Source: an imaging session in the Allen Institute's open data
# Rewarded for what it already did: a motor cortex neuron that won water without firing more

A mouse earned water with one neuron in its motor cortex, and then with another. The first cell succeeded on all nine of its trials with little help from its own firing. The second succeeded on 74 of 95, with large bursts that peaked just before most rewards, much as a trained neuron's would. Yet it burst at least as often before it was given control, and its activity would have won just as often had the trials started at random moments.

What the session shows, then, is how the upper layers of motor cortex can meet a demand with activity they already have. The second cell's bursts rode on brief swells that involved the whole imaged patch. The swells tended to fade after each drink and return a few seconds into the next trial, and the apparatus turned them into water.

## The circuit and the task

Layer 2/3 of motor cortex is a recurrent network that combines sensory and frontal input and passes it to the deeper neurons that command movement. A brain–computer interface lets the experimenter decide which of its cells matters. In a large study of this task, the chosen neuron's response roughly doubled within 40 trials while most surrounding cells changed little (Daie and colleagues, 2026, preprint).

Here 19 hand-picked cells were followed about 125 µm deep in primary motor cortex, presumably at the top of layer 2/3, in a field about 450 µm wide, at 19 frames per second. The five-month-old male carried the red calcium indicator jRGECO1a under the Thy1 promoter, which labels pyramidal neurons (Dana and colleagues, 2018). He had also received a virus near the locus coeruleus, but nothing in these signals can be assigned to noradrenaline. He sat head-fixed in a tube, so there is no measure of running. His earlier training is not recorded, though he licked promptly from the start.

Each trial began with a tone, just as the water spout withdrew. Whenever the controlling cell's brightness passed a threshold, the spout could step 0.7 mm towards the mouth, and brighter signals made it step faster. If it completed nine steps within ten seconds, a lick released water. The first cell had control for under two minutes. After a four-minute pause, the second had it for 17.5 minutes.

Below, a burst is a calcium transient at least five times the noise, probably several spikes. Signal sizes are percentages of a cell's resting brightness. The neighbours are the 18 cells other than the second cell, and the field is their average. Numbers come from the long block unless stated.

## One cell won by noise, the other by bursting

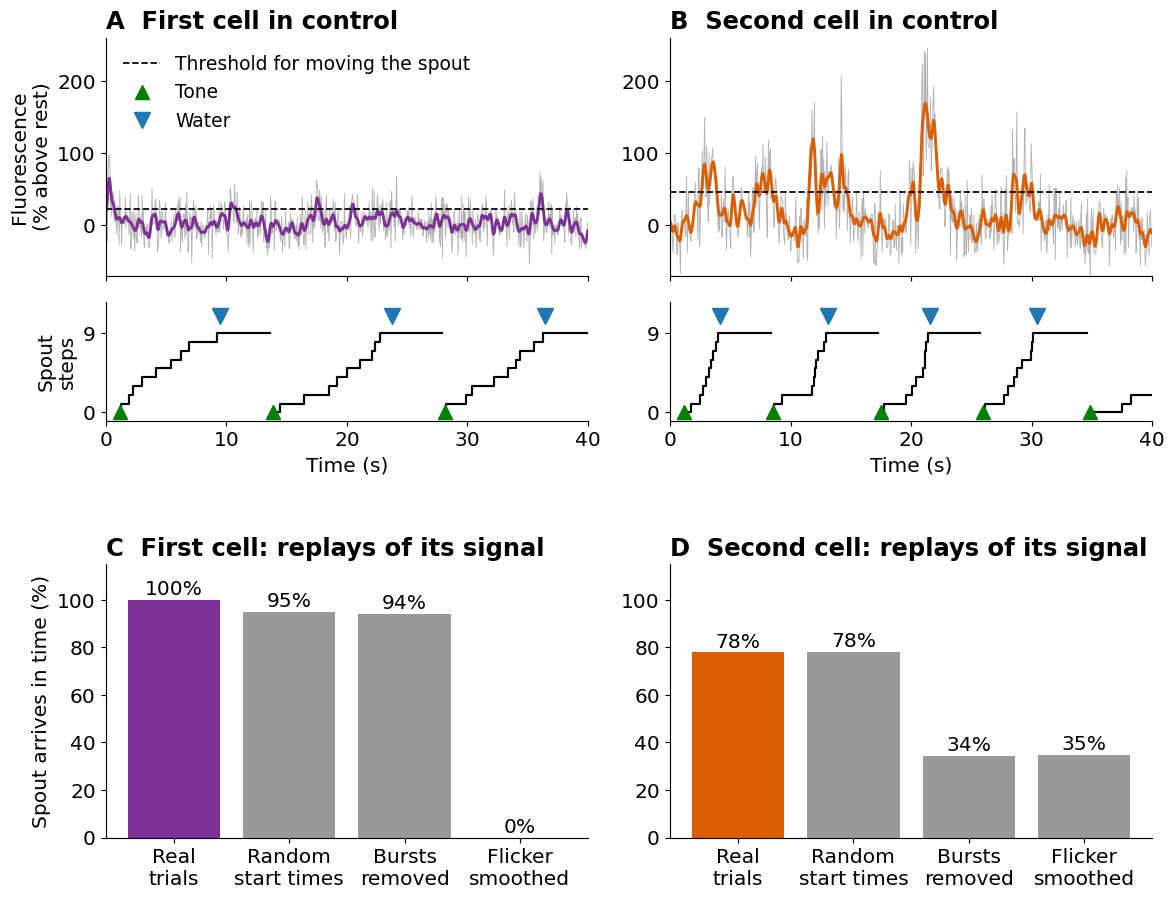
The cells were dim, perhaps because the listed laser wavelength, 920 nm, suits this indicator poorly. Their measured brightness flickered from frame to frame (grey traces), and the first cell's threshold lay only one standard deviation of this flicker above rest. The spout therefore crept forward steadily. The cell did burst, about five times a minute, but it did so during the approach on only three of nine trials. Just 10% of the steps followed a burst.

The spout's rule can be replayed on the recorded signals. Doing so reproduces all nine outcomes for the first cell and 93 of 95 for the second, so it is a fair way to ask what would have happened otherwise. With its bursts removed and its flicker left in, the first cell still succeeds 94% of the time. With its flicker smoothed away, it fails all nine trials. Its perfect score says almost nothing about its firing.

The second cell was different. It burst 10.6 times a minute, against 2.2 for the median neighbour. A typical burst doubled its brightness and lasted about 0.6 s at half height. Without bursts, its success falls from 78% to 34%. With the flicker smoothed away, which also blunts the bursts, it falls to 35%. The two sources divided the work: bursts accounted for 21% of first steps and 78% of last steps. Noise usually started the spout moving, and the neuron usually brought it home.

This matters for the animal, whose evidence about the chosen cell is the spout's motion. With the first cell that evidence was nearly meaningless. With the second, 44% of steps still came without a burst.

## Control did not make the second cell fire more

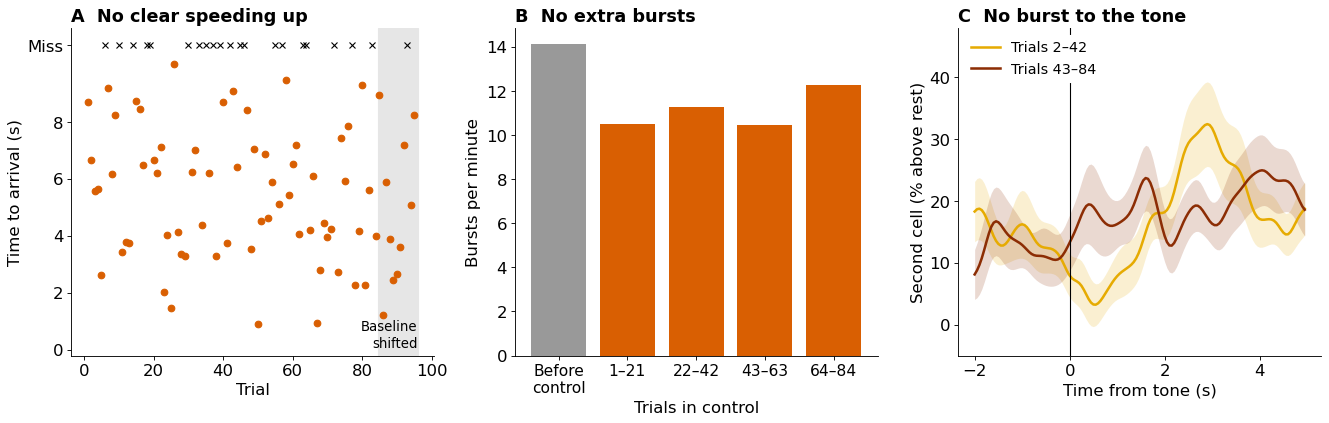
The spout arrived on 15 of the first 20 trials, 15 of the next 20, 15 of the next 20, and 19 of the following 24. Arrival times showed no reliable trend. The cell burst 10.9 times a minute in trials 1–42 and 11.3 in trials 43–84, and the bursts stayed the same size. The data allow anything from a 21% fall in rate to a 36% rise, but not a doubling. There was no lasting early gain either: it burst about nine times a minute both in trials 1–10 and in trials 31–40.

The short first block shows the same cell in the same task before it mattered. It then burst 14 times a minute. Replayed through the later rule, at the later resting brightness, that activity succeeds about 70–80% of the time. The cell was probably chosen because it was busy, which may flatter this two-minute sample, but it seems to have begun with all the activity the task required.

Nor did it concentrate its bursts where they counted. The spout could be moved during 61% of the session, and 61% of the bursts fell in that time. Trials started at random moments give the same 78% success as real ones, and the same mean duration of 6.3 s.

Two observations point the other way. First, the cell's signal in the two seconds after the tone rose from 9% above rest in earlier trials to 19% in later ones (panel C; p = 0.02 for the trend). This could be the beginning of learned timing. It was one of several windows examined, however, and it largely disappears over a three-second window. Second, ten of the last eleven trials succeeded. But at that point every cell's baseline had risen, by about 18% on average, without the extra flicker that more light should bring, which suggests an electronic offset. Without the offset, eight of the eleven succeed.

A reasonable guess is that the circuit had little to gain and a poor teacher. It already earned about four rewards a minute, and much of its feedback was unrelated to the cell's firing. The session was also short, so later learning is not excluded.

## The circuit was quiet when the tone came

Many neurons in this region are known to respond to the start of a trial (Daie and colleagues). None of these 19 did so reliably, and the field changed by only 0.8 ± 0.8% in the first second. Selection may contribute, because experimenters favour cells with weak tone responses for this task.

The cells did follow a slower cycle. About four seconds after each reward, some three seconds after the main bout of licking, the field sank 3% below its session average. The next tone typically came 4.4 s after the reward, in this trough. The second cell burst 5.7 times a minute within a second of the tone, and 14.7 times a minute two to four seconds after it. Its slow start and later activity roughly cancelled, which is why real trials did no better than random ones.

The apparatus waited for the controlling cell to be quiet before ending a rewarded trial, and this could deepen the trough. It is unlikely to be the whole cause, since the second cell also dipped at that moment in the first block, when nothing depended on it. One guess is that the animal kept still after drinking.

The spout itself may help wake the circuit. When the cell had been quiet, a burst began within 0.7 s on 16% of occasions after a step, against 11% otherwise. That would make a loop, in which noise moves the spout, the mouse senses it, and the cortex finishes the job. The evidence is weak. The effect becomes marginal once preceding activity is allowed for, and steps in the first block drew no detectable response.

## Bursts rode on activity shared across the field

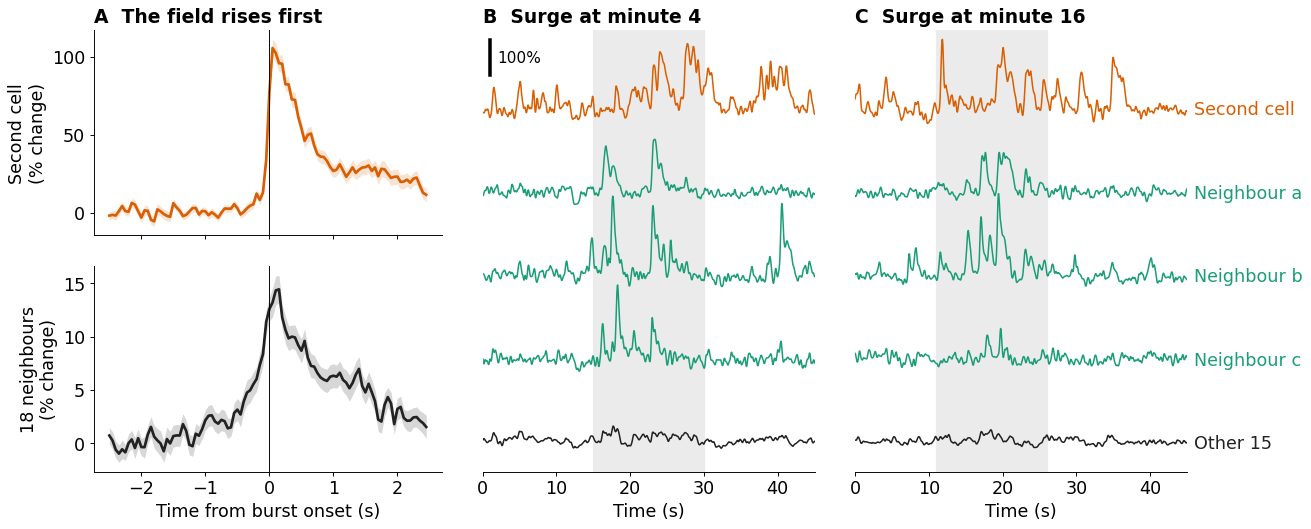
The second cell did not act alone. All 18 neighbours brightened at its bursts, by 8.5% on average. A single pattern, with every cell rising and falling together, held 24% of the variance in half-second averages, against 6% when the cells were shifted in time relative to each other. The second cell followed the rest with a correlation of 0.53 in both halves of the block. This was the third highest of the 19, though partly because its signal stood clearest of the noise.

The swell was under way before the burst (panel A). Between 0.5 and 0.2 s before 93 well-separated bursts, field and cell had each brightened by about 4% of rest. That was up to a third of the field's eventual rise, but a small fraction of the cell's, which then came abruptly. Other cells' bursts sat within swells in the same way, and over the whole block neither field nor cell led the other. One plausible mechanism is that common excitatory input builds until individual neurons cross their firing thresholds.

Some of the shared signal is surely neuropil, the mesh of axons and dendrites whose light mixes with that of each cell body. But the neighbours' own bursts, measured above the common signal, also clustered around the second cell's: 32% fell within half a second of one, where chance predicts 19%. Four neighbours kept a modest extra correlation with it, of 0.12 to 0.23, in both halves. They may share inputs with it, or simply lie close to it. Brain motion, sampled once a second and typically 0.6 µm, explained 7% of the field's variance and barely changed the coupling.

Bursts of equal size came with a larger field rise when they could move the spout than when they could not, 9.8% against 6.3%. Part of the swell may therefore reflect the approaching spout or the mouse's reaction to it.

In the deep layers of rat motor cortex, neurons strongly coupled to the population tend to be weakly related to body movement (Kells and colleagues, 2019), so shared activity need not be a movement command. Here, though, the swells were loosely tied to small shifts of the brain even between licks, which hints that the mouse sometimes moved with them. Fidgeting, arousal and internal fluctuations all remain possible sources.

## Two surges recruited the same few cells

Twice, twelve minutes apart, the field entered a much more active state for about 15 s (panels B and C above). At the height of these surges its five-second average stood 28% and 27% above rest, compared with 8% over the session. The surges took up 3% of the time but held 12% of the neighbours' bursts.

They were selective. One otherwise quiet neighbour produced all five of its largest bursts in these two episodes, and another produced four of its five. Across the 18 neighbours, the cells that rose most in the first surge also rose most in the second (correlation 0.68). The likeness rested on three cells, and fell to 0.19 without them. The second cell joined both surges.

The brain was displaced about twice as far as usual during the surges, and the block's largest sideways shift, 4.5 µm, came three seconds before the first. Displacement could distort the signals, but the responses had the fast rise and slower decay of calcium transients and peaked at different moments in different cells. My guess is that the mouse struggled or changed posture, engaging a few neurons that the task otherwise left mostly idle. Two events can only suggest such a group.

## The build-up before the lick was not needed for licking

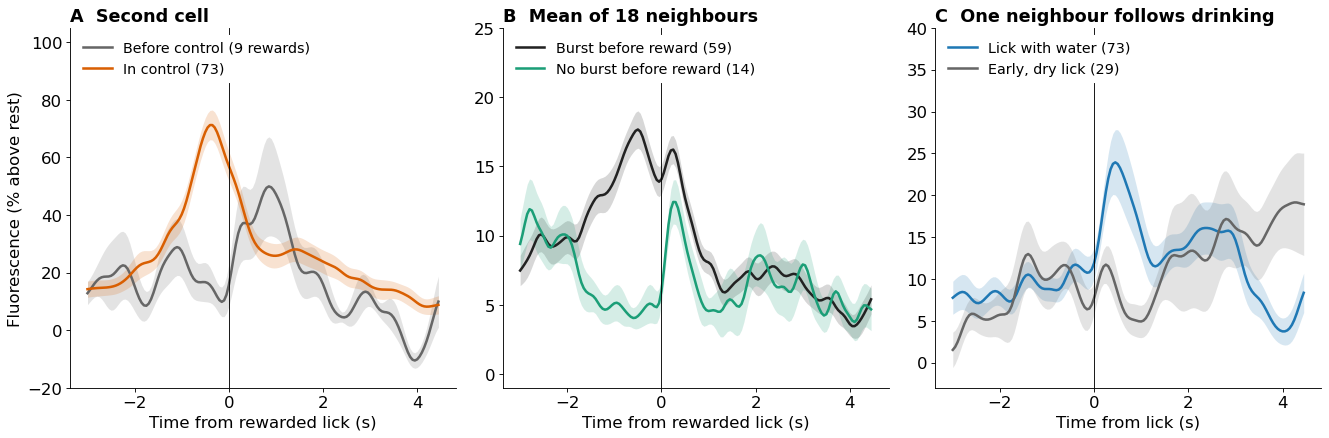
In the second before the rewarded lick, the second cell stood 43% above its average level and 16 of its 18 neighbours were also raised, the field by 6%. In motor cortex, such a ramp invites interpretation as preparation to move.

Much of it follows from the rule of the task. Bursts bring the spout, and the field rises with bursts, so both must precede reward. In the first block, when the second cell had no control, neither it nor the field rose before the rewarded lick. Instead, over those nine rewards, the cell stood 18% above its average in the two seconds afterwards (panel A). Its peak thus moved from after the reward to before it, a change that needs no plasticity, because the reward now followed the cell.

Likewise, on 14 later rewards with no burst in the preceding 1.5 s, the field showed no ramp and the mouse licked anyway (panel B), although any moment chosen for lacking a burst tends to have a quiet field. Early, dry licks were not chosen that way, and before them the field stood only about 1% above its average.

When a burst had delivered the spout, the mouse collected his water a median 0.19 s after arrival. When the spout crept in without one, he took 0.50 s (p = 0.004), close to the 0.46 s of the noise-driven first block. This need not mean that the swell readied him to act, since its size did not reliably predict the delay. Bursts drove the last steps about three times faster, and the spout came within reach a few steps early: on 54 of 74 arrivals his tongue touched it before it could deliver water. A fast spout may simply have arrived while he was still licking, or been easier to notice.

## The field followed the lick, and one cell followed drinking

A second, briefer rise peaked about 0.3 s after the tongue made contact. It also followed rewards that lacked a preceding burst, so it was separate from the ramp. It did not need water. The field stood 6.7% above its average after rewarded licks and 5.5% after early, dry ones, with no reliable difference. Touch or movement of the tongue and jaw is the likely source. Licking also shifted the brain by about 0.8 µm at the same moment, which could account for up to half of the rise.

One neighbour clearly distinguished the two kinds of lick (panel C). It showed no ramp, then rose to 21% above rest in the second after water, against 7% after a dry lick (p = 0.02). Of its 52 bursts, 32 fell within three seconds of a reward, a period covering 21% of the session. It responded similarly in both halves of the block, but burst after only 27 of 73 rewards and showed nothing in the nine earlier trials.

Reward-related activity is known in primary motor cortex (Lee and colleagues, 2022). This cell could carry it, or it could follow sustained licking and swallowing, since water drew about six licks in the first second and a dry spout about three. It was also singled out from 19, so it is a candidate and no more.

## What this session adds

In this one mouse, a busy neuron in upper motor cortex, firing in step with its neighbours, supported good performance from its first trials. It showed several marks of learned control, including frequent success, a peak before reward and a ramp in the surrounding cells, with no measurable gain in firing. Its bursts were set within a cycle of swelling activity, licking and rest. Whether the mouse produced those swells on purpose, perhaps as a habit from earlier training, cannot be told from these signals. But on this day the circuit was already producing the bursts before they were worth anything.

